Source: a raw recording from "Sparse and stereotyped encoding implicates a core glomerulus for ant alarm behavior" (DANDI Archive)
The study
The authors image odour-evoked calcium signals in the antennal lobe, the brain's first smell centre, of living clonal raider ants (Ooceraea biroi). They ask how alarm pheromones are represented across glomeruli, and how alike this is between individuals.

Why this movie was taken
It is one of many recordings, made with alarm pheromones, general odorants or paraffin oil (control) to compare odours and ants; it was not chosen for what it shows. A worker 97-104 days into adulthood received the alarm pheromone 4-methyl-3-hexanol (3%) from 2.3 to 7.3 s. Olfactory sensory neurons express GCaMP6s (ObirOrco-QF2, 15xQUAS-GCaMP6s), brighter when calcium rises. Right antennal lobe; up is lateral, right anterior, though the picture may be rotated or mirrored. Left: fluorescence. Right: rise over the first two volumes, black (0% or less) to white (+150%); falls are not shown. Forty volumes, about 1.2 s apart, 0-47.18 s; 0.385 µm per pixel. Each frame is a maximum projection of 8 of 33 planes (35-140 µm deep), so depth is lost. Sideways shifts were corrected per plane; tissue movement or depth drift can still cause speckle, patches or bright edges at right.

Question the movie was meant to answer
Does fluorescence in the antennal lobe change in relation to the odour, and if so where, when and for how long?

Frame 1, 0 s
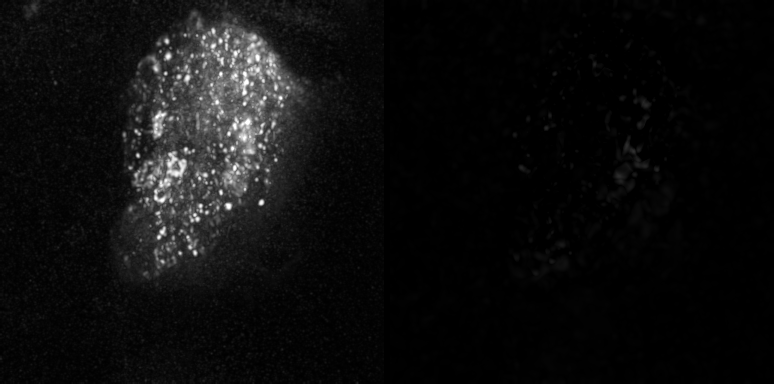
The antennal lobe is at rest, about two seconds before 4-methyl-3-hexanol arrives. Olfactory sensory neurons in the antenna send their axons here, and those carrying the same odorant receptor generally converge on one glomerulus, where they synapse onto projection neurons and local interneurons. Clonal raider ants have roughly 500 glomeruli, reflecting their greatly expanded receptor family. When odorant opens the receptor-Orco channels, the neurons fire, calcium enters their terminals and GCaMP6s brightens, so this movie reports the lobe's sensory input rather than its output. The experiment asks whether an alarm pheromone recruits a few glomeruli or many, and for how long.

Resting GCaMP6s already outlines the lobe, with diffuse neuropil and some rounded, ring-like profiles that are probably glomeruli innervated most densely at their rims. The many sharp puncta are too small to be whole glomeruli; they could be axonal swellings, reporter aggregates or autofluorescent granules in this old worker, so brightness here does not mean activity. The change map is nearly black. Its faint patches, strongest in the central part of the lobe, measure the first volume against a baseline that includes it, and could be spontaneous firing or slight tissue movement. They cannot be a response to the odour.

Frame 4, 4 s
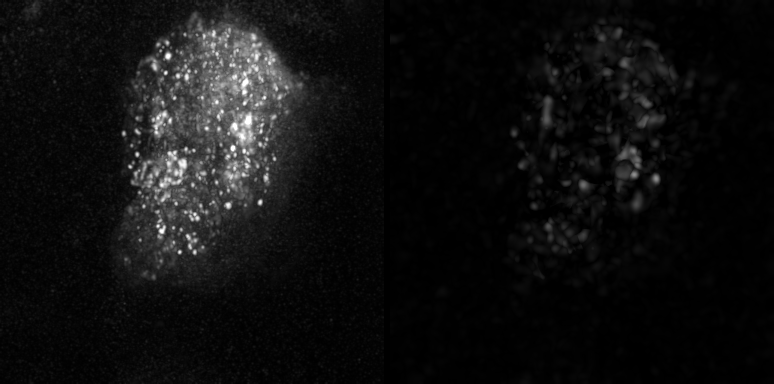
The odour has been on for just over a second, but the lobe does not yet show a clear glomerular response. A strong input should brighten whole glomeruli and hold them bright while their axon terminals keep firing. Instead, weak rises are scattered across the lobe as fragments, crescents and puncta, and several change place between successive volumes; a bright arc around one rounded profile fades within one volume as others appear.

The ring-like profiles in the resting fluorescence have also blurred and the puncta have rearranged, so the tissue has probably shifted in depth. The clearest candidate, a rounded central profile with a brighter rim, was already faintly raised before the odour, which favours movement or spontaneous firing.

Onset near the odour is weak evidence, because the first two volumes are dark partly by being the baseline. A small sensory response could still be hidden here; glomeruli that stay bright and then decay after 7.3 s would support one.

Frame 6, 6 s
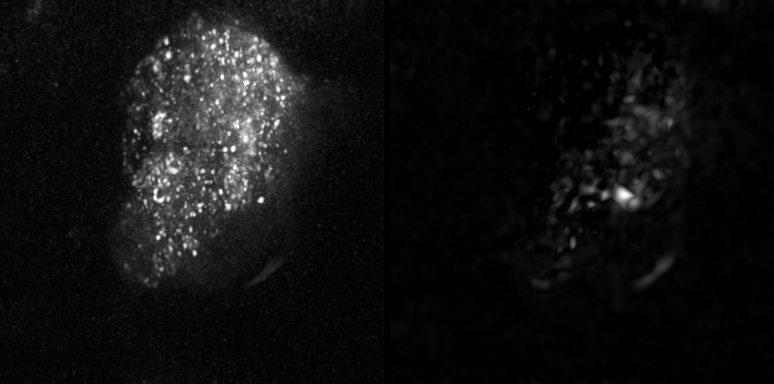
The alarm pheromone has probably not yet produced a lasting glomerular response; what changes most is the position of the brain. At 5 s the rounded central profile that was only rim-bright fills in evenly, as a glomerulus would if calcium rose throughout its terminals, but it is gone one volume later. Sustained odour input should last longer, and in a second recording of this ant with the same odour no lasting rise begins before about 6 s. A tissue shift or brief spontaneous firing is therefore likelier.

The strongest rise at 6 s is a compact patch roughly 10 µm away, at the lobe's margin. A ring-like profile sharpens there in the resting fluorescence, as if a glomerulus with densely innervated edges had been carried into the imaged depth. The puncta rearrange, much of one side of the lobe loses its rises, and a curved strip of tissue appears outside the lobe, where odour-driven glomeruli cannot be. The ant may be struggling in reaction to the alarm signal, which would tie movement to odour time. The patch must persist once the tissue settles to count as sensory input.

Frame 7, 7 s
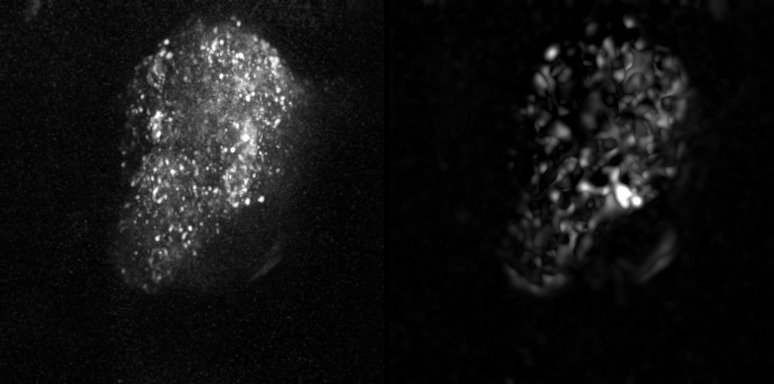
The lobe has plainly moved again as the odour pulse ends, so most of this sudden, lobe-wide rise is probably displaced tissue rather than broad recruitment of sensory neurons. The new rises form a mosaic of small patches and crescents with dark seams, not filled glomeruli, and the resting fluorescence now differs from the start more than at any earlier moment. Rises also rim the lobe at opposite ends, and the strip outside it widens; this fits a new depth or deformation better than a simple sideways slide. Paraffin oil alone, in another ant, also gave scattered rises near the start and, weakly, the end of its pulse, so a change in airflow may jolt the brain.

The compact marginal patch becomes stronger and sprouts short arms, but it sits on a ring-like profile and sharp puncta that have come into view in the resting fluorescence. In a second recording of this ant with the same odour, this place stays dark. Displaced neuropil is therefore likelier than calcium here. A faint, even rise within the lateral-anterior lobe is smoother than the mosaic around it and could be the first sensory input, but it is too weak to tell.

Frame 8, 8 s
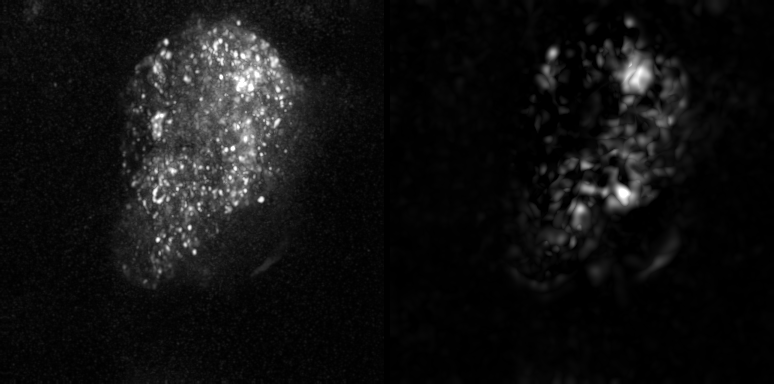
The sensory input to a glomerulus, or a small group, on the lateral-anterior side of the lobe has very probably just risen sharply. A patch about 12 by 15 µm, a plausible size for a glomerulus, goes from a faint, even rise at 7 s to a strong one within one volume, and the same neuropil brightens by about a quarter relative to the rest of the lobe in the raw fluorescence. Much of the surrounding mosaic fades meanwhile, so a lobe-wide shift does not explain it. A narrow dark seam could separate two neighbouring glomeruli, or be a displaced punctum.

The rise comes about a second after the odour nominally ends, but late arrival of odorant at the antenna is likelier than an off-response: with the same odour, a second recording of this ant and two other ants show rises beginning at 6-7 s, while the pulse is nominally still on.

A smaller oval rise also appears abruptly in the medial lobe, from about 10% to nearly 70%. The second recording has a rise at the corresponding place, so another responding glomerulus is likely. The marginal patch holds its place for a third volume, though weaker and without its bright satellite; shifting puncta and the remaining strip outside the lobe show that the tissue has not fully returned, and movement remains the better explanation there.

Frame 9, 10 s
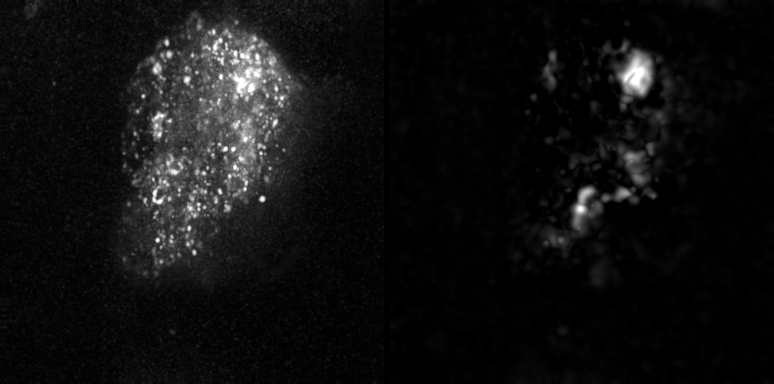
The sensory axon terminals of the lateral-anterior glomerulus, or small group, now very probably hold raised calcium. As the brain settles, with the strip outside the lobe gone and most of the mosaic fading, this patch stays in place, strengthens and gains a cleaner, rounded edge. A displacement artefact should have weakened with the rest. It is still rising or near its peak more than two seconds after the odour's nominal end, which suggests delayed delivery, lingering odorant or prolonged firing; slow GCaMP6s decay could prolong the signal but would not strengthen it. The dark seam persists too, but no such seam crosses this patch in a second recording of the same ant, so a punctum displaced since baseline is likelier than a glomerular boundary.

Two neighbouring medial glomeruli are probably responding as well. The smooth oval rise is brighter, and the bead and arc beside it, which might pass for shifted puncta, fall where the second recording shows a ring-shaped glomerulus filling next to an oval one. A moderate patch in the central-anterior lobe is newly coherent and also matches a responding site there, so it is probably another glomerulus. The marginal patch seen from 6 s has shrunk to a weak fragment as the strip vanished, so it was probably mostly movement.

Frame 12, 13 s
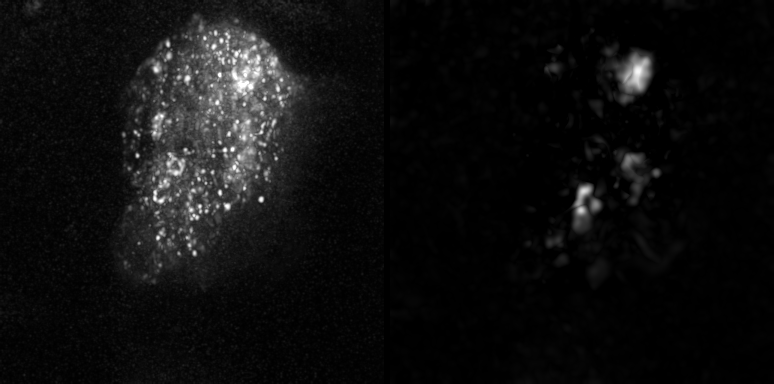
The sensory terminals of the lateral-anterior glomerulus, or small group, still hold raised calcium and are only now starting to recover. The patch keeps its place and outline while its bright core dims modestly after 10-11 s, to about three quarters of its peak some six seconds past the odour's nominal end. Firing has probably fallen without stopping, perhaps because odorant lingers; slow calcium clearance and GCaMP6s kinetics would also stretch the decay. In fruit flies, odour-evoked calcium in sensory axons can likewise outlast the stimulus (PMC5960692).

Between 11 and 12 s the puncta rearrange again, and a faint strip reappears outside the lobe, yet this patch barely changes, which argues further against movement. The two medial rises also survive that shift. The oval peaks near 11 s and its beaded, ring-like neighbour near 12 s, so both probably report calcium in separate glomeruli, with displaced puncta adding some of the dark lines.

The central-anterior patch fills in at 11 s, then breaks into an arc and fades. A second recording of this ant shows a filled rise at the same place that lasts much longer, so this glomerulus probably responds here too, with movement hiding part of it. The remains of the marginal patch are gone by 12 s, supporting movement there.

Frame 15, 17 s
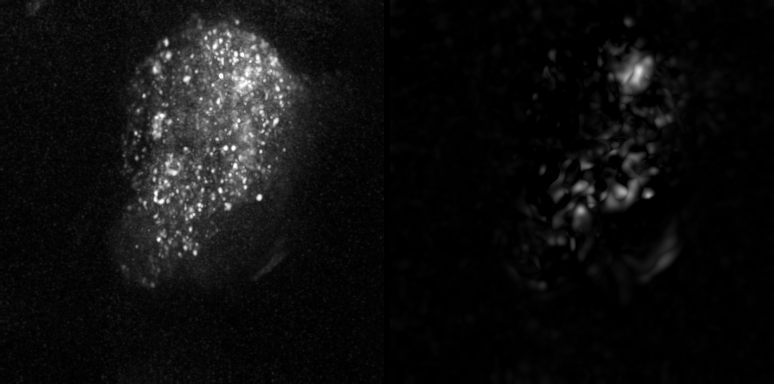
The sensory terminals of the lateral-anterior glomerulus, or small group, are slowly returning toward rest while the brain shifts around them again. The patch fades stepwise from 13 to 17 s, to a little over half its peak, but keeps its place and its dark seam, even as a mosaic of crescents and puncta spreads through the central and medial lobe. The same neuropil dims just as gradually in the raw fluorescence, so waning firing, calcium clearance and slow GCaMP6s decay probably explain most of the fall.

The new mosaic is probably not a second wave of sensory input: the strip outside the lobe returns with it, clear even in the raw fluorescence, and a patch reappears at the nearby margin much as it did around 6-8 s. That recurrence without a new odour pulse strengthens the movement reading there.

The two medial glomeruli are harder to follow. The smooth oval dims steadily and stays, as calcium clearing from its terminals would. Its ring-like neighbour breaks up abruptly at 17 s, which is too fast for clearance; the shift has probably carried it partly out of the imaged depths rather than revealed it as false, because the same pair responds in a second recording of this ant. The central-anterior site is now buried in the mosaic.

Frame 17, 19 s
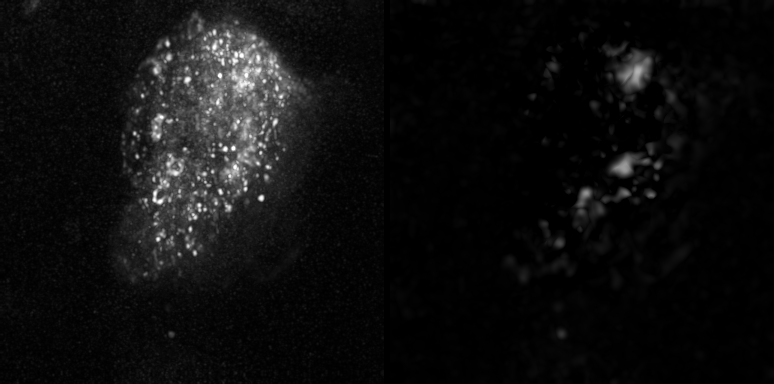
The sensory terminals of the lateral-anterior glomerulus, or small group, still hold about half of their peak signal nearly 12 seconds after the odour's nominal end. The patch barely changes at 18 s and dims at 19 s, keeping its place and seam while the brain moves around it. This fits a slow return toward rest.

The central and medial mosaic lasts through 18 s, then mostly collapses within one volume as the strip outside the lobe almost vanishes. Such joint loss supports displaced tissue rather than a second wave of input. As the tissue settles, a compact central patch appears within about 5 µm of the central-anterior rise of 10-12 s. A second recording of this ant still shows a rise at this site at 19 s, so the patch is probably the same glomerulus with some calcium left, carried back into the imaged depths, rather than a new, late response.

The medial oval and its ring-like neighbour are distorted at 18 s and return weakly at 19 s. Their underlying signal is falling, and the abrupt changes in shape are probably movement.

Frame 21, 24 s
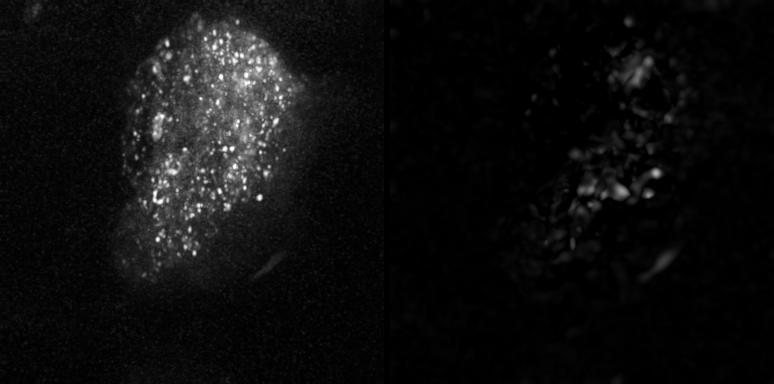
The sensory terminals of the lateral-anterior glomerulus, or small group, have lost almost three quarters of their raised calcium signal by about 17 seconds after the odour's nominal end. The patch fades from volume to volume in the same place, leaving a weak core beside the persistent seam. Waning input and calcium clearance probably explain this: the raw fluorescence falls as steadily, and a second recording of this ant declines over a similar time, though movement still blurs the exact rate. The medial oval has faded over the same interval.

The compact central patch from 19 s breaks up at 21 s, returns at 22-23 s and vanishes again at 24 s. Calcium should not switch like that, so the flicker is movement; beneath it, a central glomerulus with fading calcium is probably passing in and out of the imaged depths.

A smaller rise just medial to it strengthens at 21 s and holds its place through 24 s. It lies where the marginal patch stood at 6-8 s, the outside strip reappears and persists with it, and this place stays dark in the second recording. It therefore probably marks a maintained displacement rather than sensory input.

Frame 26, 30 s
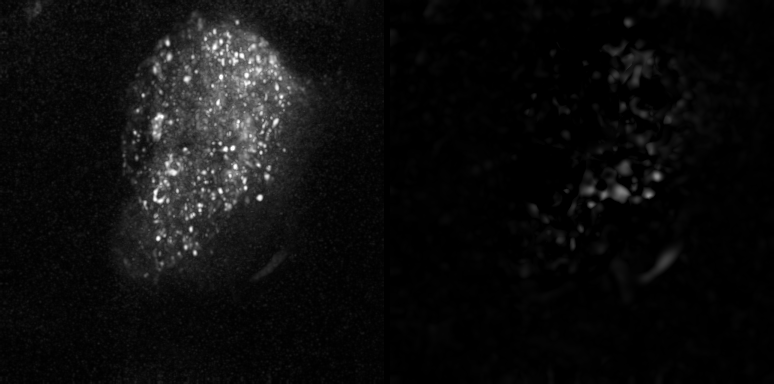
The sensory terminals of the lateral-anterior glomerulus, or small group, are now probably close to resting calcium, about 22 seconds after the odour's nominal end. Their smooth core is still recognisable at 27 s, but by 30 s only faint fragments remain, no more distinct than the speckle elsewhere in the lobe. The smooth medial oval and the central patch are no longer distinct either, so the other responding glomeruli have probably recovered too. Any residual calcium can no longer be separated from movement.

The brain jerks repeatedly meanwhile. Rises line the anterior edge at 25 s, vanish at 27 s as ring-like profiles sharpen in the resting fluorescence, then return around much of the lobe at 28 s before fading. Flicker this fast and widespread fits tissue displacement, not new sensory input.

The medial rise that held its place through 24 s becomes a curved band at 27 s and regains its old shape at 28 s, which argues for shifted neuropil. It outlasts a dimming of the outside strip at 25 s, however, so the two are less tightly linked than I suggested.

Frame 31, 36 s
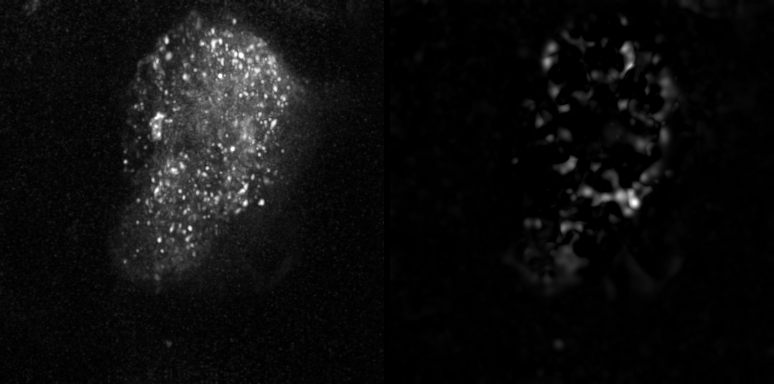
The lobe shows no convincing new sensory input almost half a minute after the odour's nominal end, and the tethered brain is still shifting. Rises spread across the lobe at 34 s as the outside strip returns, mostly fade at 35 s, then reappear at 36 s as beads and crescents around its margins. The medial end brightens in the raw fluorescence at 35 s and stays brighter at 36 s, as when a different depth or tissue shape is sampled. GCaMP6s in a whole set of glomeruli would not normally collapse and return in new places so fast.

The lateral-anterior glomerulus needs a small correction: its faint, streaked remnant is recognisable again at 33 s, so I lost it too early at 30 s. That may be residual calcium or displacement; by 36 s its centre is dark and a bright crescent lies along its edge.

Movement this prolonged could reflect lasting alarm, but ordinary body movements would fit equally well, so it no longer points specifically to the odour.

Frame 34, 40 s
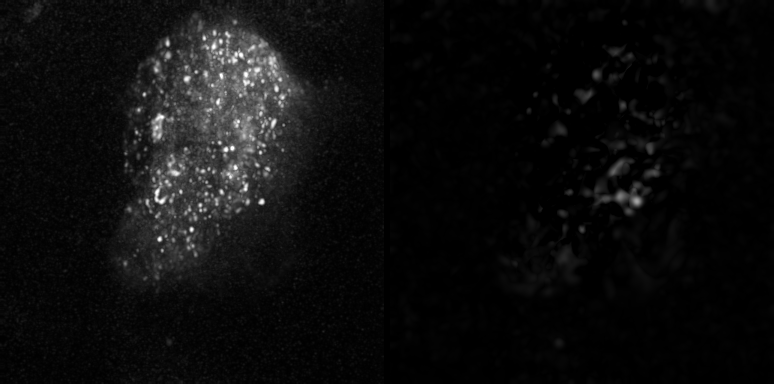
The brain probably holds a displaced position for two or three volumes, then partly returns, and the lobe still gives no convincing sign of new sensory input. The beaded rises around its margins keep much the same arrangement from 36 to 39 s while the outside strip sharpens into a band visible in the raw fluorescence. By 40 s the strip and most of the rises have faded together. Their survival over several volumes means that speed alone does not exclude calcium, as I implied at 36 s; this joint loss is the stronger evidence for movement.

The crescent that replaced the lateral-anterior glomerulus breaks up at 39 s and is nearly gone at 40 s, leaving no distinct patch. Any odour-driven calcium there has probably returned close to rest.

A beaded cluster at the medial margin outlasts the collapse, dimmer, with a new oval rise beside it. Its beads resemble shifted puncta, so residual displacement is likelier than a glomerulus responding more than 30 s after the odour.

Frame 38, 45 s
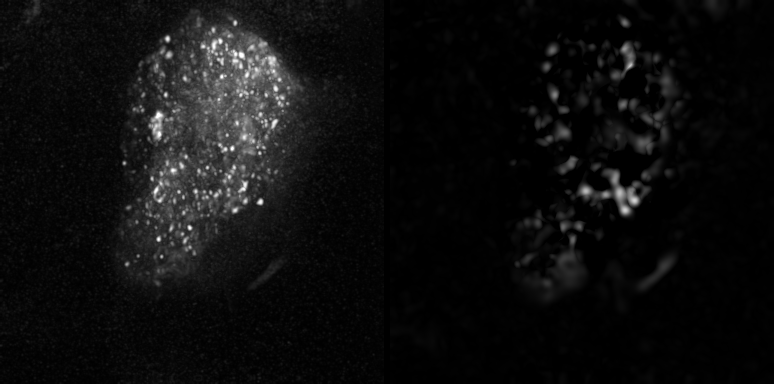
The antennal lobe still shows no convincing new sensory input almost 38 seconds after the odour's nominal end; the brain seems to be shuttling between positions. The oval rise and medial beads seen at 40 s are rearranged at 41 and 42 s, then return at 44 s in nearly the same layout, brighter, before becoming a branched cluster at 45 s. Revisiting one tissue position explains this better than terminals repeatedly loading and clearing calcium within a volume or two, although spontaneous firing could add to the brightness.

The outside strip is a poorer gauge of movement than I assumed at 40 s: at 42 s it is sharp while the mosaic is weak, and at 41 s the reverse. Different parts of the tissue probably deform or change depth separately.

No filled patch re-forms at the lateral-anterior glomerulus, only fragments, so its earlier sharp rise and slow decay were a single episode, as expected after one odour pulse. A faint, smooth central rise at 45 s is too brief to interpret.

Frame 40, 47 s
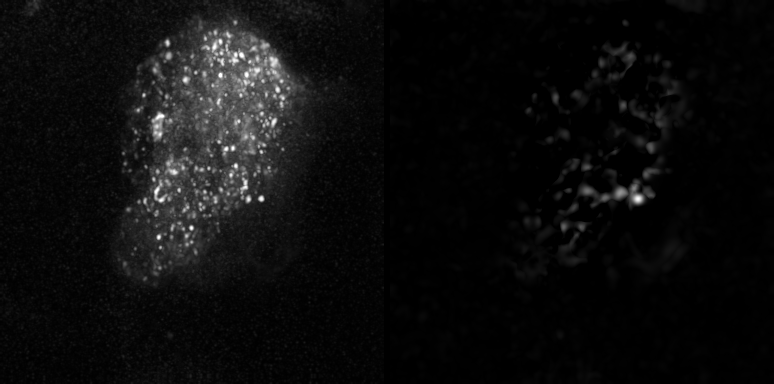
The antennal lobe ends the recording with no convincing late sensory input, about 40 seconds after the odour's nominal end, as the brain shifts once more. The outside strip almost vanishes at 46 s while much of the mosaic holds, and the mosaic dims only at 47 s, supporting separate movement of different parts. The medial cluster condenses into one intense bead, which dims but stays. It is far smaller than the earlier glomerular patches and coincides with a sharp punctum in the raw fluorescence, so a displaced punctum is likelier than active terminals. The smooth central rise fades within two volumes.

No filled patch returns at the lateral-anterior glomerulus. Its sharp rise at about 8 s, peak near 10-11 s and loss over the following 15-20 s are the clearest sensory response to 4-methyl-3-hexanol. Two medial glomeruli and a central-anterior one probably responded with it, since a second recording of this ant repeats all four sites. That is still sparse input for a lobe with roughly 500 glomeruli, but movement could hide weaker ones. A ketone alarm pheromone, 6-methyl-5-hepten-2-one, raised none of these sites clearly in this ant, which argues for odour selectivity; a paraffin-oil trial in the same ant would still be needed.

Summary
Olfactory sensory neurons carry odour information from the antenna into the antennal lobe, where axons sharing a receptor generally converge on one glomerulus. GCaMP6s reports calcium in their terminals, so this movie shows input to the lobe, not its output. At 0 s the lobe was at rest. During the 4-methyl-3-hexanol pulse (2.3-7.3 s), scattered rises appeared, but the brain was shifting and most were probably displaced tissue. A lateral-anterior patch about 12 by 15 µm, probably one glomerulus or a small group, rose sharply at 8 s, peaked near 10-11 s, fell to half by about 19-20 s and was only fragments by 30 s. It kept its place while mosaics elsewhere came and went, as expected if terminals loaded calcium and slowly cleared it. Two neighbouring medial glomeruli and a central-anterior one probably rose with it at 8-12 s, although movement broke up their shapes. From about 17 s until the end, the brain repeatedly changed position or shape, and the new rises, including the medial bead at 47 s, were probably movement.

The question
Yes. Fluorescence very probably rose in relation to the odour in a lateral-anterior glomerulus or small group, and probably in two medial glomeruli and a central-anterior one. The lateral-anterior patch is absent at 0 s, strong at 8 s, near its peak at 10-11 s, still filled at 17 s and gone by 36 s, so the response lasted roughly 15-20 s beyond its peak. The medial pair and the central patch peaked at 11-12 s and were lost among movement by about 24-30 s. A second recording of this ant with the same odour repeats all four sites within a few micrometres. The other alarm pheromone, 6-methyl-5-hepten-2-one, did not clearly raise them in this ant, and paraffin oil in another ant gave only brief scatter. The patch at the medial margin, seen at 6-8 s and again later, is dark in the second recording and was probably displaced tissue. The input looks sparse, but movement or the projection could hide weaker glomeruli, and paraffin oil was not checked in this ant.

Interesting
1. The response rose mainly after the odour's nominal end and lasted long. Rises begin at 6-7 s in the second recording and in two other ants given this odour, so odorant probably arrives late; a pure off-response is unlikely. Its long tail could be lingering odorant, persistent firing or slow clearance. I am fairly sure of the timing, less of the cause. Measuring odour concentration at the antenna, varying pulse length and recording from sensilla would separate these.

2. The four sites respond together but are not equally visible. The medial pair, an oval beside a ring-like glomerulus, looked like shifted puncta until the repeat showed the same pair. The dark seam across the lateral-anterior patch does not recur there, so it is more likely a displaced punctum than a boundary. I am fairly confident of the sites, less of how many glomeruli each contains. Unprojected planes and anatomical segmentation would tell.

3. The brain moved in repeated bouts, and some displaced positions recurred. Scattered rises near the pulse's start also appear with paraffin oil, so airflow may jolt the tissue; later bouts could be alarm-driven struggling, or ordinary muscle or gut movement. I am confident of movement, but not of any link to alarm. Filming the body with longer baselines and paraffin-oil trials in the same ant, plus a calcium-insensitive red marker, would test this.

